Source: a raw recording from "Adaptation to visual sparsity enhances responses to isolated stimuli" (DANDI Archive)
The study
The authors image genetically targeted neurons of the motion-vision pathways in the optic lobe of living, head-fixed Drosophila by two-photon microscopy while the fly views light and dark patterns. They ask how these neurons adapt to stimulus sparsity, that is, whether contrast changes are rare and isolated or dense.

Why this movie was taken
It is one recording of many, covering several cell types in the ON (brightening) and OFF (darkening) pathways; it was not chosen for what it shows and may be uneventful. Tm1 neurons, OFF-pathway medulla cells, express GCaMP6f (brighter = more calcium; w+; R41G07AD UAS-GC6f; R74G01DBD/+) in a female 2-7 days old. Top: fluorescence, background subtracted. Bottom: change from each pixel's median in the clip (grey none, white brighter, black dimmer). One plane, first minute of 13 min; four raw frames averaged, about 0.31 s per frame at the stated 13 frames/s (the file also carries a conflicting rate of 3). Stimuli and their times are not recorded, nor is the scale; orientation may be rotated or mirrored. Speckle is photon noise; paired black and white edges may be motion; faint stripes may be stray stimulus light. Bleaching was not corrected.

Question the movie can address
Does calcium in Tm1 neurons change during this minute, and if so where, when and in what pattern?

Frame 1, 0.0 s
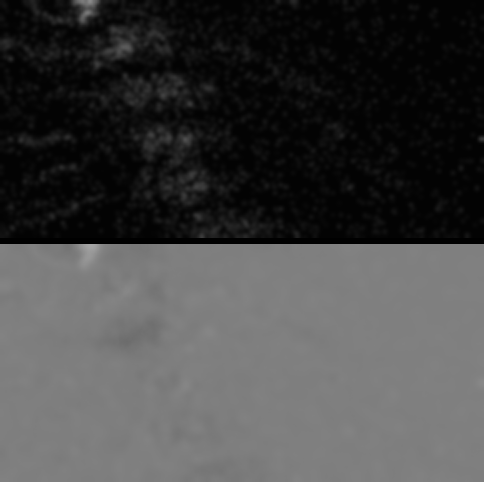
Tm1 neurons carry the OFF pathway from medulla to lobula. Each visual column has one, which samples a small patch of the fly's view. From other work, Tm1 dendrites in the outer medulla take input mainly from the lamina neuron L2, Tm1 depolarises when its patch darkens, and its cholinergic terminal in the first lobula layer helps drive T5, the first direction-selective OFF cells. Depolarisation opens voltage-gated calcium channels, so GCaMP6f reports activity, smoothed over a few hundred milliseconds. The study asks whether such responses rescale when contrast changes are rare or dense.

Here the labelled arbors form a slanting chain of separate clumps, with thin neurites running toward them from one side and, barely visible, fine fibres leaving obliquely on the other. This fits a row of neighbouring columns whose axons continue past their arbors, so they are probably medulla arbors rather than endings, since Tm1 endings lie wholly within the first lobula layer [PMC6338461]. The exact layer cannot be confirmed.

Most arbors sit close to their median calcium level and glow weakly, as expected for GCaMP6f near rest. Two places differ: the structure at the end of the chain, cut off by the field edge, is above its median, while an arbor two clumps along is slightly below. Calcium is therefore not uniform across columns, though tissue movement at the edge could also cause the brighter spot.

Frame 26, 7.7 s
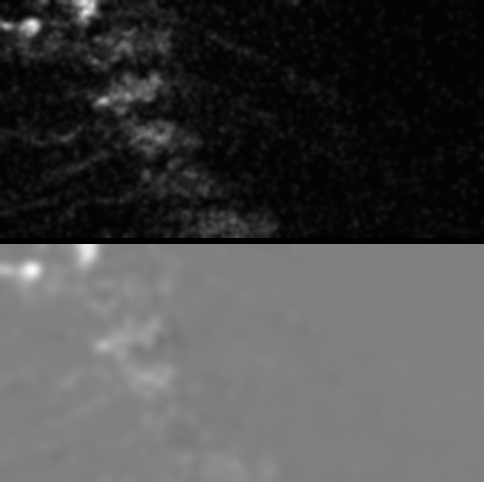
Tm1 calcium starts to follow the stimulus light, rising mainly when it dims. Faint stray light, visible as photon noise in the empty tissue, comes on at about 4 s, drops at 5.2 s, returns from 6.2 to 7.1 s and drops again. At 5.2 s, just as the light falls, the whole chain and some incoming neurites are up; by 6.5 s, with the light back, most arbors are near median. At 7.7 s, after the second drop, the edge structure and several arbors are raised again. Rises that clear within about a second fit transient depolarisation at darkening, then calcium extrusion and GCaMP6f unbinding.

The columns do not respond alike. The arbor next to the edge one is already up at 4.9 and 6.8 s, before the light falls, which is unexpected for an OFF cell and may reflect what its patch of the view contained. The arbor two clumps in rises weakly at 3.7 s, while the light is steady.

A very bright swelling on a thin neurite appears beside the edge structure at 7.7 s. The neurites there have changed course, so local movement may contribute to it. The arbors keep their places, so the shared rises are better explained by calcium.

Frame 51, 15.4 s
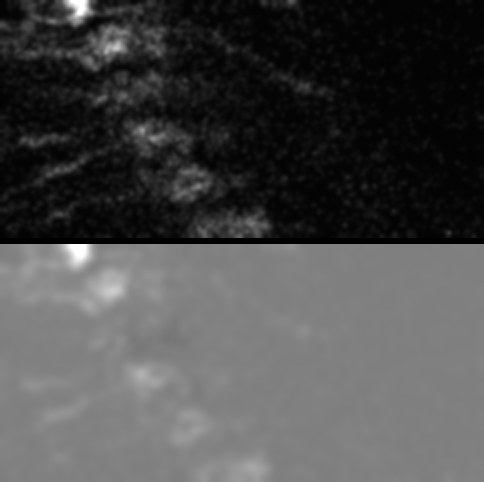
Tm1 calcium now rises and falls in a steady rhythm of about 2 s, in step with light that probably flickers on and off for about a second each. The edge structure peaks at 9.5, 11.4, 13.5 and 15.4 s and the far-end arbor at nearly the same times, just after each fall in the stray light. Both are back near median by the next bright phase. This is the transient OFF response expected of Tm1.

The columns share the rhythm but differ in timing and strength. The arbor next to the edge one peaks at 8.9, 11.1, 12.9 and 15.1 s, about half a second before the edge and far-end ones and while the light is still on. The middle arbors rise more weakly, and the one two clumps in has its strongest rise at 11.7 s. The timing does not run in order along the row, so nothing here suggests a moving edge. Different delays could come from what each column's patch contained or from surround effects, but the movie cannot separate these.

The edge structure, its looping neurite and several axons fade and return in the same places with each cycle, so calcium explains this better than focal shifts. Only the bright swelling of 7.7 s, which has gone, remains doubtful.

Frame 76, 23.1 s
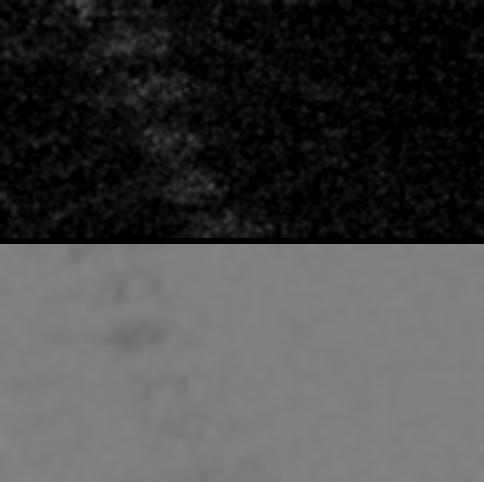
Tm1 calcium gives the last response of the rhythm, falls to rest while the light stays low, then rises briefly when the light returns. The stray light drops at 17.2 s and stays low. By 17.8 s the edge structure, the three arbors beside it, the far-end arbor and an incoming neurite are up, while the second-to-last arbor, slightly raised at 17.2 s, is nearly back. By 19.1 s all are near median although the dim period continues. Tm1 therefore signals the darkening itself, not how long darkness lasts, as expected of a transient OFF cell.

At 21.2 s the light comes on and stays on. About 0.6 s later the arbor next to the edge one rises strongly, with much smaller rises in the others, and by 23.1 s it has fallen back. A rise after brightening is unexpected, because Tm1 terminals in other work did not respond to bright bars [PMC8371135]. This column also led in the flicker, so its patch may have seen something different, or its surround may have been driven; this is a guess.

The chain is now at or slightly below median. Since the median includes active periods, this probably marks return to rest rather than active inhibition.

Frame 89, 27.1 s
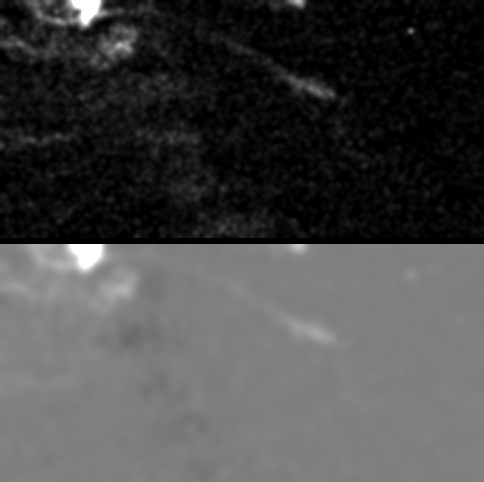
Tm1 calcium stays low for over three seconds under steady light, the longest quiet spell so far, then surges at the edge end of the row. From 23.1 to 26.5 s the whole row sits at or slightly below median, and no column rises alone. The stray light does not change, so this quiet fits cells that answer contrast changes rather than steady brightness.

At 27.1 s the edge structure with its looping neurite becomes very bright, within about 0.3 s. A spot at the field edge and an oblique neurite on the far side of the row brighten with it. The next arbor is up too, but only in the half facing its incoming neurite, while those farther along remain slightly below median. These processes lie in the same places as during the earlier flicker, when the edge structure, loop and oblique neurite brightened together, so calcium entry explains their return better than a shift of the brain. The swelling of 7.7 s lay elsewhere and is not part of this pattern.

Without a change in overall light, the likeliest drive is darkening that has so far reached only the patches viewed by the edge end.

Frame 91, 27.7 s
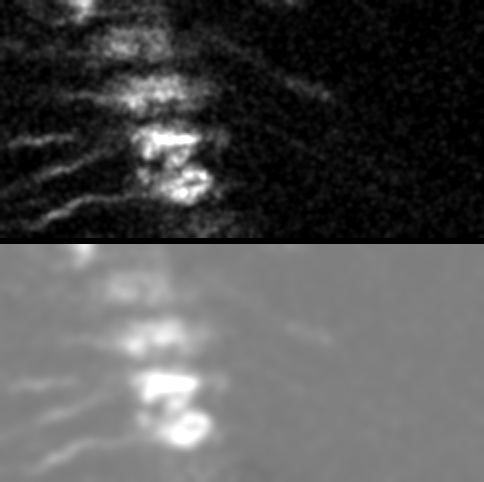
Tm1 calcium rises in sequence along the row, spreading from the edge end. At 27.4 s the arbor next to the edge one leads, the next is clearly up, and the two beyond are only starting to rise. By 27.7 s the leader has dimmed, while those two are the brightest in the row and the far-end arbor stays near median. The incoming axons brighten too, as expected if depolarisation opens calcium channels along the neurite as well as in the arbor. One neurite segment brightens before the arbor it points to, and may belong to a neighbouring column outside the plane.

This ordered rise is the first sign of a sweep. A dark edge crossing neighbouring patches could probably produce it, though two time steps cannot exclude separate local darkening. The stray light stays steady, so a narrow dark feature is more likely than a darkening of the whole view. Focus explains the sequence poorly, because arbors hold their places as their ranking reverses.

The edge structure and oblique neurite are bright at 27.4 s and then fade with the edge end, so they take part in the same wave.

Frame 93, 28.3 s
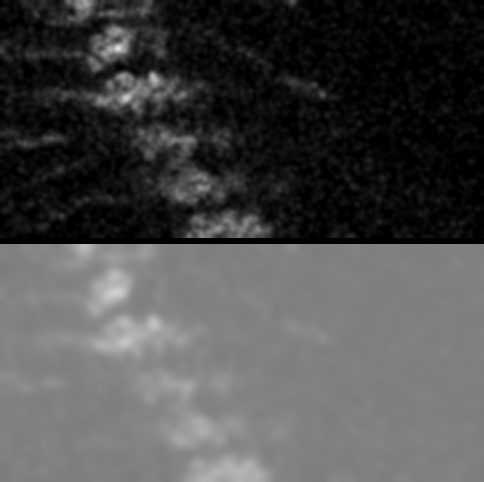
The Tm1 rise reaches the last column of the row as the columns before it recover. The far-end arbor, near median at 27.7 s, is clearly up at 28.0 s. Meanwhile the two arbors that were brightest have begun to fall, the nearer to the far end more slowly, and by 28.3 s both are down to less than a third of their peaks. Their incoming axons dim with them, so calcium is probably being cleared from neurite and arbor alike.

The peak has now passed along the row in order, taking about 0.6 s from the arbor next to the edge one and 0.9 s from the edge structure, which strengthens the case for a dark feature crossing neighbouring patches. Tm1 itself need not be direction-selective to show such a sequence.

At 28.3 s the arbor next to the edge one and its neighbour brighten again, moderately. In the first, only the half facing its incoming neurite rises, while the other half keeps falling. The row has not moved, so this is probably a real second response in part of the arbor, or in one of two cells overlapping there. A second darkening could explain it.

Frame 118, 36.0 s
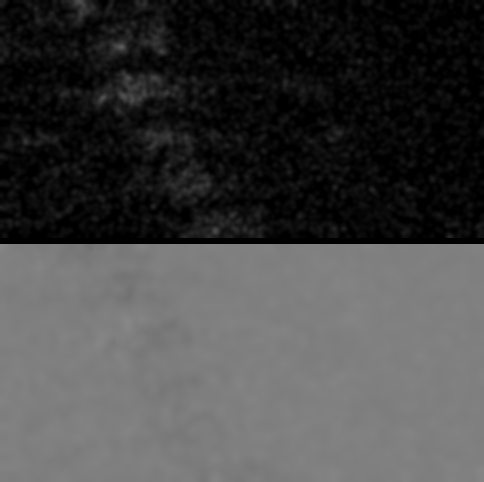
Tm1 calcium drops back to rest along the whole row and stays there, in the longest quiet spell so far. By 29.5 s, 1.2 s after the last rise, nearly every arbor has returned to about its median and the incoming axons have faded; only the second-to-last arbor is still slightly raised, and it too has cleared by 30.8 s. The arbor next to the edge one is the last of the strongly raised ones to fall, holding part of its second rise until 28.9 s. Such quick recovery fits calcium extrusion and GCaMP6f unbinding once depolarisation ends, with no sign of a sustained plateau.

From 30.8 to 36.0 s no column rises at any moment. The two arbors next to the edge one sit below median throughout, without a dip and return of their own; their medians include many active periods, so this is probably their resting level rather than inhibition. The arbors remain recognisable in the plane, so loss of focus is unlikely to explain the quiet. The stray light is steady and unchanged from before the sweep, so these patches probably saw no effective darkening.

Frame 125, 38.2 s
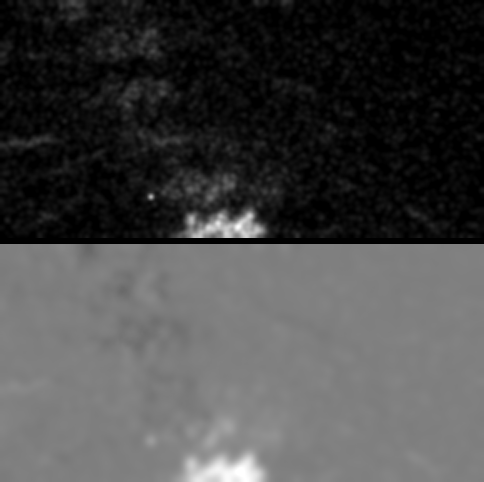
Tm1 calcium surges in the far-end column, ending a quiet spell of about seven seconds. From 36.0 to 37.5 s every arbor stays at or slightly below median. At 37.8 s the far-end arbor is barely raised; by 38.2 s, within about 0.3 s, it far outshines the rest of the row. It keeps its position as it brightens, so calcium entry during strong depolarisation explains this better than a focal shift.

The second-to-last arbor rises only moderately, while the two next to the edge one remain below median. Such a steep difference between neighbours fits darkening that has so far reached mainly one column's patch. In the earlier sweep this column was last to rise; now it leads, so the drive probably starts from the other side, though one step cannot show a sweep.

The overall stray light does not change as this column rises, so the darkening is probably local rather than a dimming of the whole view.

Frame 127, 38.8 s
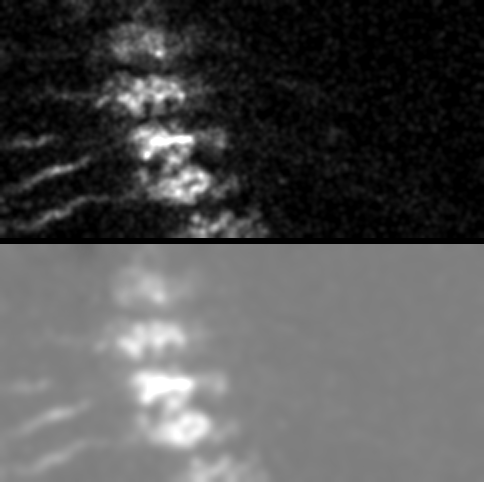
Tm1 calcium now sweeps along the row in the opposite direction from the earlier sequence, confirming the reversal I could only suspect at 38.2 s. The far-end arbor leads, and by 38.5 s the second-to-last is brightest and the third from the end is rising, while the two next to the edge one are still at or below median. By 38.8 s the third from the end is brightest, those two have risen in turn, and the far-end arbor has lost much of its signal. The edge structure has not yet joined.

A dark edge crossing the patches the other way would probably drive this order. Both directions recruit the columns strongly, as expected of inputs that supply T5 with timing rather than direction selectivity themselves.

The axon running to the second-to-last arbor is brighter at 38.8 s, when that arbor is already dimming, so its calcium may peak slightly later than the arbor's here. The arbors stay in place as their ranking changes, which favours calcium over focus.

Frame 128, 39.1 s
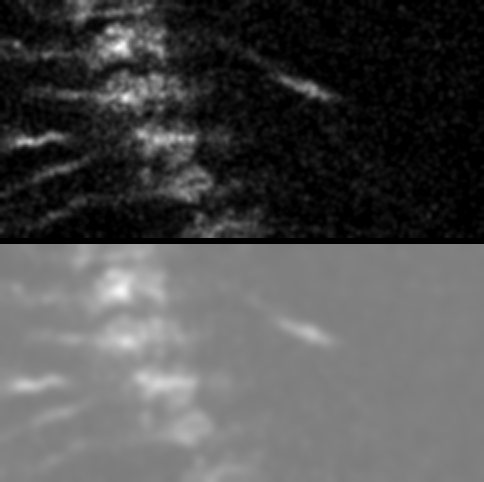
The Tm1 sweep now nears the edge end of the row, while the columns that led it recover. The arbor next to the edge one is now the brightest, and part of the edge structure is starting to join. The second-to-last arbor has lost most of its rise, and the third from the end is also falling. These fading arbors stay in place, so calcium clearance explains their dimming better than defocus. The peak has crossed the row in roughly 0.9 s, further supporting a dark edge probably moving opposite to the earlier one.

The incoming axons follow the same order: those nearer the edge end brighten as the two nearer the far end dim. Any delay of axon behind arbor is therefore short.

An oblique neurite also brightens on the far side of the row, in the place where it brightened with the edge end at 27.1 s. The row has not shifted, so this neurite is probably active, and probably belongs to a column at the edge end.

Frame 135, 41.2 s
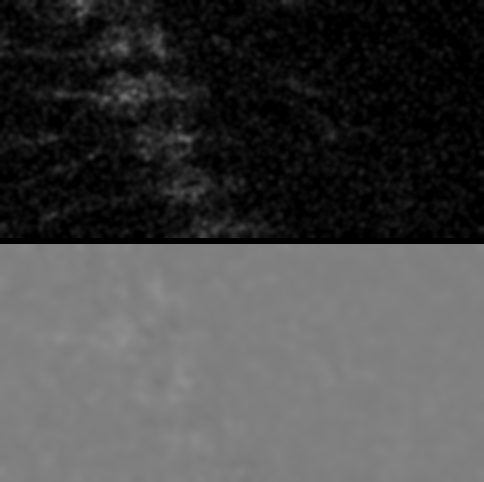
The Tm1 sweep reaches the edge, and then the row goes through a second, weaker rise before falling to rest. The edge structure peaks last, at 39.4 s, and loses two thirds of its signal within about 0.3 s, much as it did after each darkening in the earlier flicker. The arbor next to the edge one dims at 39.4 s and rebounds by 40.0 s. The second-to-last arbor, which had lost most of its signal, also recovers to peak at 40.0 s, and the two between rise slightly at 39.7 to 40.0 s. These arbors are therefore driven again about 1 to 1.5 s after their first peaks.

This second rise is not a clear sweep. The arbors peak almost together, and neither the far-end arbor nor the edge structure rejoins. A second dark feature or a brief rebound of excitation could explain it.

By 40.6 s the arbors and axons are falling, those nearer the far end most. The arbor two in from the edge one is the last to clear, reaching about median at 41.2 s. The arbors hold their places, so calcium clearance fits this decline. The oblique neurite fades without a second rise.

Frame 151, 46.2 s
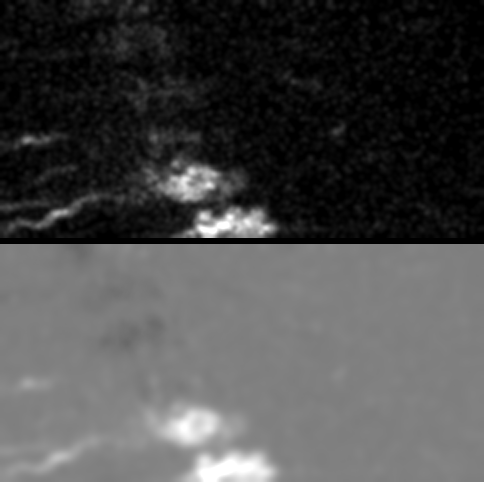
Tm1 calcium rests for about four seconds, then surges in the two columns nearest the far end. From 42.2 to 45.2 s the row stays near median, apart from a small rise in part of the arbor next to the edge one at 43.1 s. The far-end arbor rises first, clearly up at 45.8 s while the second-to-last is still near median. By 46.2 s both far outshine the others, while the third from the end is barely above median and the arbor two in from the edge one is slightly below. Both keep their places, so strong depolarisation and calcium entry explain the rise better than defocus.

A sharp boundary between neighbouring columns probably marks how far a darkening has reached. The same end led at 38.2 s, so this may be another edge from that side, but two columns alone cannot show a full sweep.

The axon leading to the second-to-last arbor is bright too, and was already rising at 45.8 s. A neurite segment pointing to the third-from-end arbor brightens before that arbor; either axon calcium can lead, or the segment belongs to a neighbouring column outside the plane.

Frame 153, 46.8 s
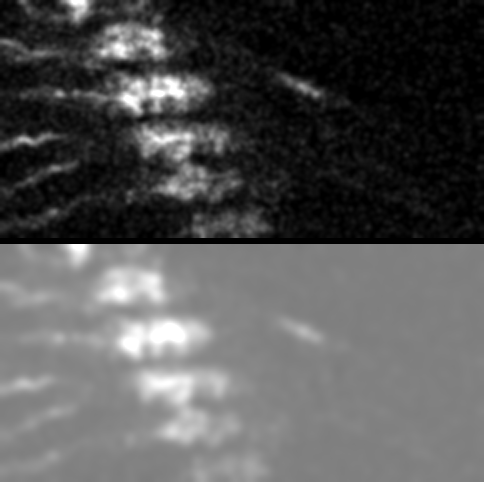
Tm1 calcium sweeps from the far-end column to the edge, confirming the direction I could only guess at 46.2 s. By 46.5 s the third-from-end arbor has risen steeply and the second-to-last is brightest, while the arbor two in from the edge one is just starting. By 46.8 s that arbor leads, the one beside it and part of the edge arbor have joined, and the three nearer the far end are fading in order. All hold their places, so calcium entry and clearance explain this better than focus.

The order and pace resemble the sweep at 38.2 to 39.1 s, so a similar dark edge probably crossed these patches again. Each column is already falling within about 0.3 s of its peak, which suggests a brief depolarisation.

The incoming axons follow the same order. The oblique neurite beyond the row brightens again as the sweep reaches the edge end, just as at 39.1 s, so it is probably an active process rather than a focal shift.

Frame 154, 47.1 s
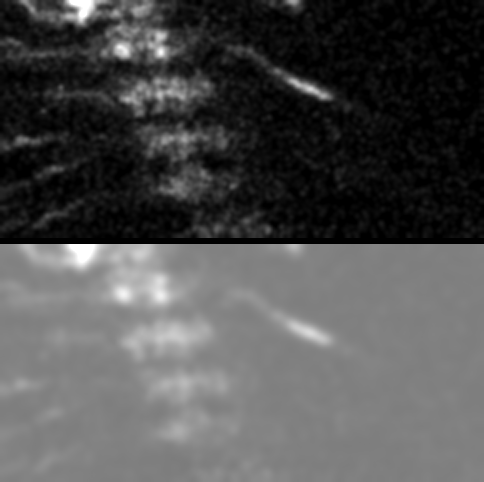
The Tm1 sweep leaves the row at the edge end, and the columns behind it recover in the order they were recruited. The arbor two in from the edge one, which led at 46.8 s, loses much of its rise within 0.3 s; the third-from-end and second-to-last are only modestly above median, and the far-end arbor is back near it. Their axons dim too. The arbors hold their places, so this decline fits calcium clearance after a brief depolarisation.

At the edge end calcium is still climbing. The edge structure brightens to its peak and shows its looping neurite, a separate bright spot appears at the field edge, and the neighbouring arbor is dimmer but still raised on both sides. The same set of processes lit up together at 27.1 s, which suggests that they share a drive. The oblique neurite also brightens to its peak and more of its length toward the row becomes visible, as expected when calcium makes a dim process bright enough to see. It therefore seems to follow the edge end, the last part of the row that this sweep reaches.

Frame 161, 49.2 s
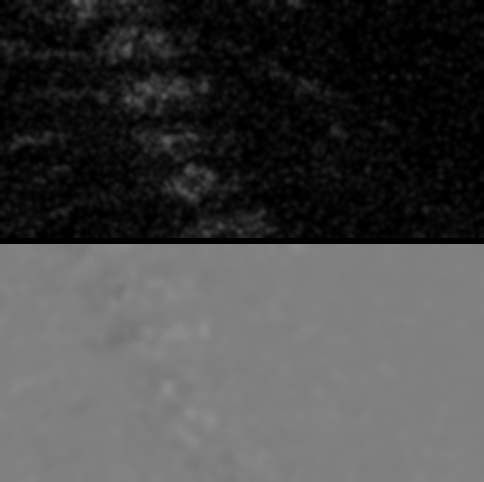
Tm1 calcium returns to rest along the whole row, with the far-end columns settling first and the edge end last, completing the sweep in its order of recruitment. The second-to-last arbor is near median by 47.7 s, while the arbor two in from the edge one and its neighbour nearer the edge are still raised; by 48.6 s all are about at median and the axons have dimmed. This gradual fall fits calcium extrusion and GCaMP6f unbinding. Unlike after the sweep at 38 to 39 s, no shared second rise follows about a second later, so probably only one dark edge passed, or any rebound was too weak to see.

The oblique neurite and edge structure fade steadily in nearly the same place, alongside the arbors, so calcium is the likely cause of their brightening.

At 48.9 s the second-to-last arbor brightens slightly in place, about a tenth as much as in the sweep, and is back near median by 49.2 s. This fits a weak, local response, although it lasts only one time step.

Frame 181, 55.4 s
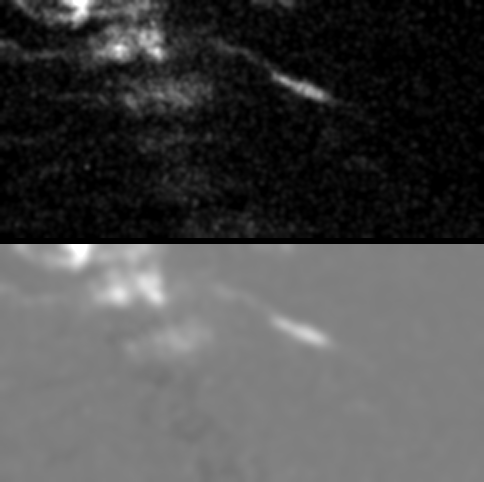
Tm1 calcium makes modest, patchy rises, rests, then surges at the edge end of the row. The arbor next to the edge one and its neighbour are slightly up at 49.8 to 50.2 s. By 51.4 s the arbor two in from the edge one, its neighbour nearer the edge and the second-to-last arbor are raised, along with several axons, while the third-from-end arbor stays near median. This skipped column fits scattered local drive better than a sweep. All are near rest from 52.3 to 54.5 s, and at 55.1 s every arbor is at or below median.

At 55.4 s, within about 0.3 s, the edge structure and the arbor beside it become very bright and the next is moderately raised, while those beyond are at or slightly below median. A dark edge has probably entered from this side, as at 27.4 s, though one step cannot show a sweep.

The oblique neurite, faintly visible during the quiet, brightens strongly in place, so calcium entry is likelier than defocus. The looping neurite and edge spot return with this activity, as they have each time the edge end was strongly driven.

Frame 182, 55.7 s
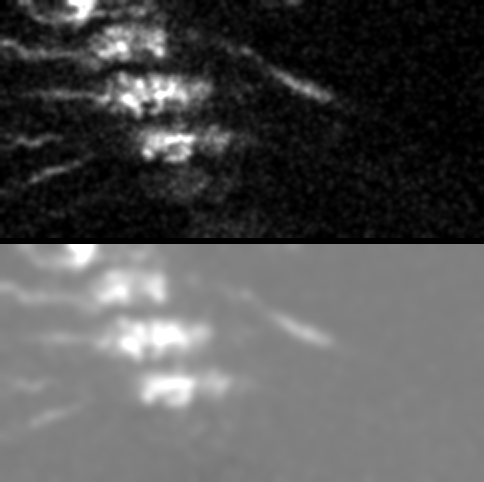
Tm1 calcium sweeps from the edge end toward the far end, confirming the direction I could only guess at 55.4 s. Within 0.3 s the arbor two in from the edge one goes from moderately raised to one of the brightest in the row. The third-from-end arbor jumps from about median to nearly the same level. The second-to-last arbor is only starting to rise, and the far-end arbor has not joined. This is the order seen at 27.4 to 28.0 s, so a dark edge probably crossed these patches in that direction again. The arbors hold their places, which favours calcium entry over a focal shift.

The incoming axons brighten along with the arbors, again with no clear lag.

The oblique neurite is already dimming slightly, in place, as the wave moves on. It brightened late in sweeps that ended at the edge and early in this one, so its activity probably follows the edge end's part of the view.

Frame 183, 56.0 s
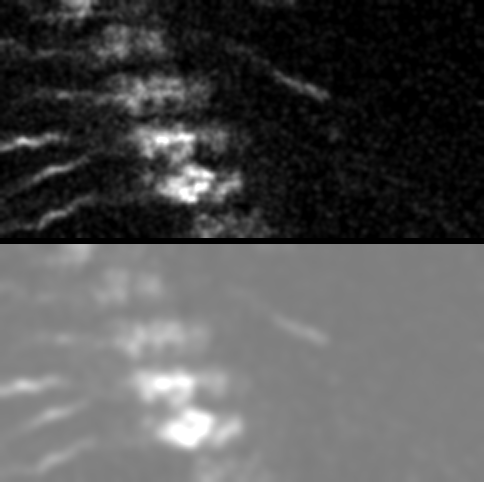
The Tm1 sweep moves on toward the far end, with calcium surging in one column as the columns behind it recover. In about 0.3 s the second-to-last arbor goes from barely raised to the brightest in the row, and the far-end arbor is just starting to rise. The third-from-end arbor is still high, though its side portion has dimmed. The arbor two in from the edge one and its neighbour have already lost much of their signal. This repeats the order seen at 27.4 to 28.0 s, which strengthens the case for a similar dark edge probably crossing these patches in the same direction.

The arbors hold their places, so calcium entry ahead of the wave and clearance behind it explain the change better than focus. The axons show the same handover: those near the edge end fade, while the one pointing to the second-to-last arbor brightens from almost nothing together with that arbor.

The edge structure and oblique neurite keep dimming in place, in step with the edge end.

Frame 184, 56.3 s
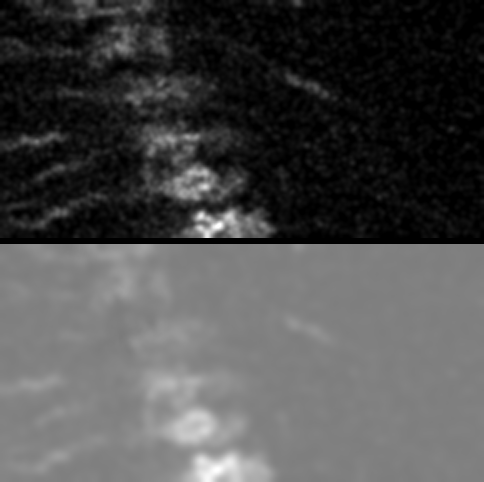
The Tm1 sweep reaches the last column of the row, completing its crossing from the edge end in roughly 0.9 s. The far-end arbor, only starting to rise at 56.0 s, is now the brightest. The second-to-last has already lost a good part of its signal, the third from the end most of its rise, and the two nearer the edge are only slightly above median. Calcium therefore enters and starts to clear within about 0.3 s in each column, as expected if a dark edge probably depolarises each cell only briefly. The pace is similar to that of the opposite sweep at 38 s, so neither direction looks clearly slower along this row.

The incoming axons dim together with the arbors, including the one pointing to the second-to-last, so axon calcium does not clearly outlast arbor calcium. The oblique neurite keeps fading.

The edge structure is back near its median, which leaves fainter processes beside it visible as a flat band along the field edge. The arbors hold their places, so movement does not explain the ordered handover.

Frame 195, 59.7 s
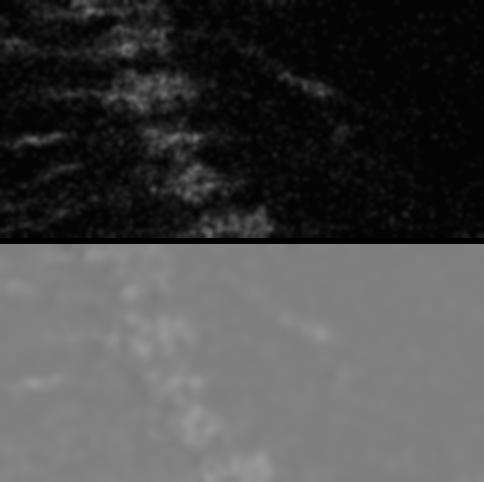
Tm1 calcium rises again at the edge end just after the sweep, then at the far end as the light dims, and settles into weak, scattered activity instead of full rest. At 56.6 s, only 0.3 s after the sweep reached the last column, the arbor two in from the edge one surges, with its edge-side neighbour also up, and at 56.9 s both are still raised while the third-from-end and second-to-last are at about median. A similar rebound followed the same-direction sweep at 28.3 s. The stray light has not yet changed, so a second dark feature or a rebound of excitation is possible.

From 57.2 s the stray light falls and stays low. By 57.5 s the far-end arbor, already recovering, is clearly raised again with a smaller rise in the second-to-last, and the edge structure rises unevenly. This is probably an OFF response to the dimming, as in the early flicker, rather than a second wave along the row; the third-from-end arbor barely joins.

At 58.5 s the edge structure and the arbor two in are up once more, and by 59.7 s most columns sit only slightly above median with no leader. These cells therefore still respond soon after a strong sweep.

